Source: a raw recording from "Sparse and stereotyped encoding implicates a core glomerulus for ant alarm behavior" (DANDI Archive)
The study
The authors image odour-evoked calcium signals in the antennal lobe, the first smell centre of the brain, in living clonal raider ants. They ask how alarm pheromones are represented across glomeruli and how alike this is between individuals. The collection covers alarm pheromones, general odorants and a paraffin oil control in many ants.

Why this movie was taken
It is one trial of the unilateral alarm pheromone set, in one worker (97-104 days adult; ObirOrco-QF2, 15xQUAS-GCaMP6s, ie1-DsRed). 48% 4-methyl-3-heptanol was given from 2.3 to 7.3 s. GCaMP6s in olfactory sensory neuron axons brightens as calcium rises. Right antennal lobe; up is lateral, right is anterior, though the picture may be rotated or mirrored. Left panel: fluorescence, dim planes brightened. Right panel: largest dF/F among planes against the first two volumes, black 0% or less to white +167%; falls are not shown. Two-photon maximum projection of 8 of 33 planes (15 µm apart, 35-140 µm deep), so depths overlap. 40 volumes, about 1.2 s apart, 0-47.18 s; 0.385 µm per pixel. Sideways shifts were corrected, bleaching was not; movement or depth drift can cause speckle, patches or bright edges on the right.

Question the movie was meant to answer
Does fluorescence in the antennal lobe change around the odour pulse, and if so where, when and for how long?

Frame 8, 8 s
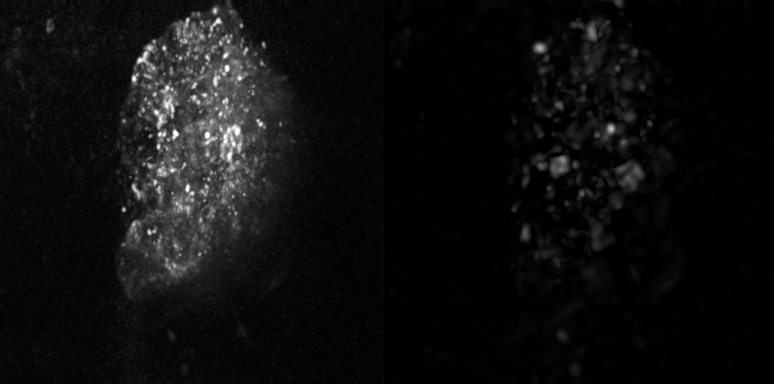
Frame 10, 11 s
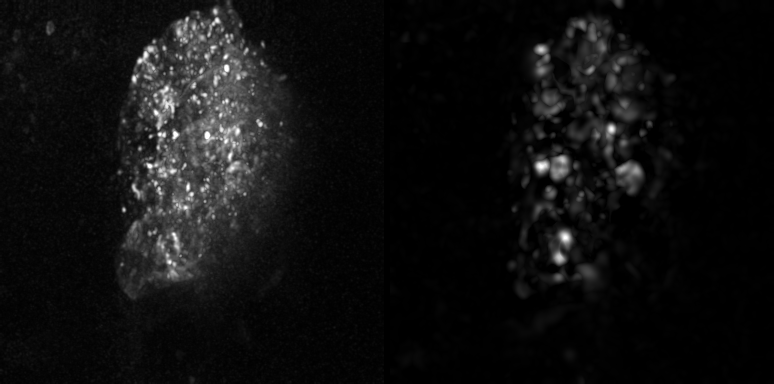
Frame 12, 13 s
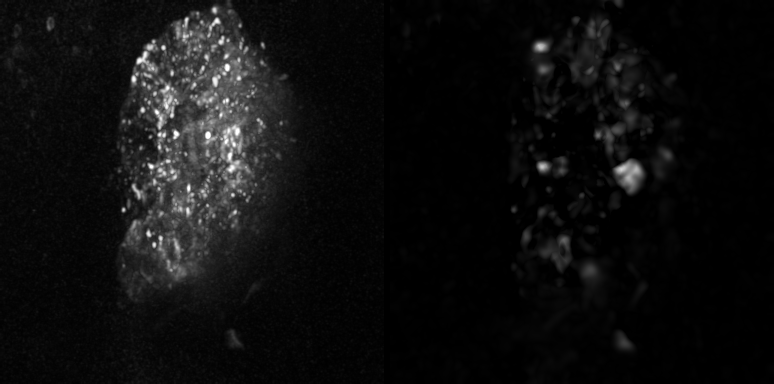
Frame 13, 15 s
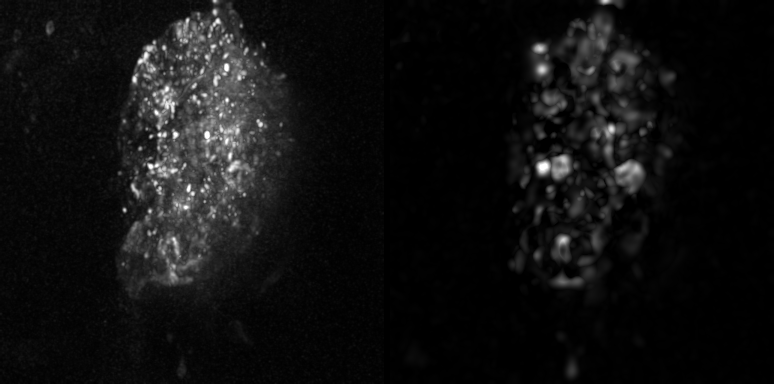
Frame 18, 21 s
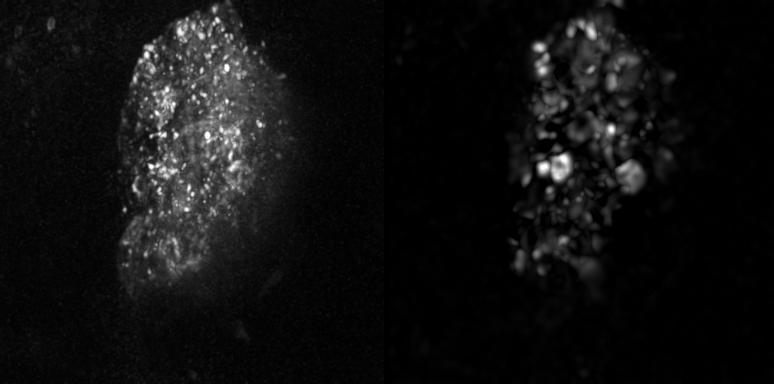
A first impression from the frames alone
One dominant glomerulus responds slowly and outlasts the 5 s alarm pheromone pulse by about 20 s. A filled, sharply bordered patch appears at 8 s, peaks at 13 s (about 90% in the notes) and is near rest by 31-33 s. It survives the partial return toward baseline depth at 13 s, when most other rises vanish, and stays low after 33 s while displaced patches come back. GCaMP6s decay alone should be faster, so lingering odour, prolonged receptor firing or slow axonal calcium clearance is likely needed. The notes already make the main point; the long duration remains unexplained.

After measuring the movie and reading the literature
Alarm scent response outlasts a short odour puff
In all four recordings of three ants given a 5-second puff of one alarm scent, a spot in the smell centre lit up late and took roughly 25 to 40 s of the recording to fade by half, but a non-alarm odour did the same elsewhere in another ant, and the cause is untested.

The tests that would settle the cause are missing: odour measurement at the antenna, receptor spikes, paraffin oil, matched concentrations and depth registration. What follows shows a response, not its mechanism.

After the alarm alcohol 4-methyl-3-heptanol, a compact region at the front of the middle antennal lobe brightened to 88% dF/F at 13.3 s and fell below half its peak at 26.6 s. Much of the other brightness in this movie is depth movement. This patch survived the return toward starting depth at 13.3 s, keeping 115% of its neighbouring frames against a lobe median of 48%, and its raw fluorescence rose relative to its surround. The projection or display therefore did not create it.

How long it lasts is less certain. Half-fall in this movie ranges from 25.4 to 39.9 s by measure, and the tissue drifted. Taking the largest change among planes can also reshape a decay. The nominal pulse is a poor clock: the laboratory describes a 3 s delay, and responses in all six movies reached 20% of peak at 6.0-9.7 s. Part of the outlasting is probably delivery delay. 'One' glomerulus is too strict, since a lateral spot also rose in both trials of this ant.

A slow dominant response appears in 4 of 4 heptanol recordings from 3 ants. It is not particular to this odour: the one propionic acid movie is as slow, at another site. The one 3% hexanol movie, from the same ant, is faster at two sites. Concentration and chemical changed together, so neither can be credited.

I first read the fast hexanol site as evidence against slow calcium clearance, and early-rising, late-fading glomeruli as a sign of sensitive receptors. Both are weaker on checking. The main movie's own time constant, 9.2-12.2 s, lies close to hexanol's 7.4-8.3 s; only the steadier repeat, 14.6-19.2 s, differs clearly, and the two sites are not proven to be the same glomerulus. Early rise tracked persistence among 5 sites in one movie at 6-7 s but not significantly at 8.5 s, and the earliest of 3 sites in another faded quickest.

Lingering concentrated odour after delayed delivery remains the simplest account, at about 60%. The nearest paper opened, PMC11265976, describes time series of the same odour in named alarm glomeruli, including earlier 90-day ants; the source paper itself was unavailable. Prolonged receptor-neuron responses are known in flies. This is a real response of an ordinary kind, with its duration poorly fixed.

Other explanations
1. Heptanol-specific slow receptor switch-off, odour already gone: about 15%. Sites fade differently within one heptanol trial, and there is a fly precedent (PMC4735300). Against: propionic acid is as slow in 1 of 1 movie. Untested.
2. Slow axonal calcium clearance or indicator: about 15%. Against: the nearby hexanol site in the same ant decays with tau 7.4-8.3 s, against 14.6-19.2 s in the steadier heptanol trial. For it, or at least against my reading: in the main movie itself heptanol tau is only 9.2-12.2 s by dF/F, close to hexanol, and the raw patch/ring measure gives hexanol 17.7 s, heptanol 28.5 and 20.8 s. Same glomerulus not proven: overlap 0.28 after registration.
3. Depth movement creating the patch: under 3%. It can distort amplitude and decay.
Remainder: a mixture or another cause.

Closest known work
Nearest, opened: PMC11265976. Same species, indicator, laboratory, odour and concentration; time series of named alarm glomeruli; reports a slower decline for 3-hexanone in PGb of old ants. Not found in the parts read: how long heptanol responses last or why. Left as new here: only the numbers, and the caution about delivery delay and drift.
Opened, passages: PMC5960692 (fly receptor-neuron axons show odour-specific prolonged calcium after 10 s odours; different insect and indicator). PMC4735300 (fly receptor fires up to about 220 s after 0.5 s of particular odorants; spikes). PMC4994068 (intense odour gives sustained peripheral firing in fly, sharpened at terminals; voltage). PMC3499765 (fly dynamics depend on receptor type). Not opened, abstract opening only: PMC11449909 (duration coding in moth receptor neurons).

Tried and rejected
Drift as the cause of the patch: rejected. Display scaling or projection as the cause: the raw left-panel patch rises against its ring to about 1.8. The projection could still alter the decay: the right panel takes the largest dF/F of 8 planes, 15 um apart, hides falls and may switch plane, so overlapping depths can merge glomeruli. No frame averaging in time is described. 'First to rise lasts longest' as a general rule: not upheld. A clear calcium-clearance refutation: weakened, because it depends on which heptanol trial and measure is used. Same-ant identity of glomeruli: registration partial, overlap 0.39-0.46 for main and 0.28 for hexanol.

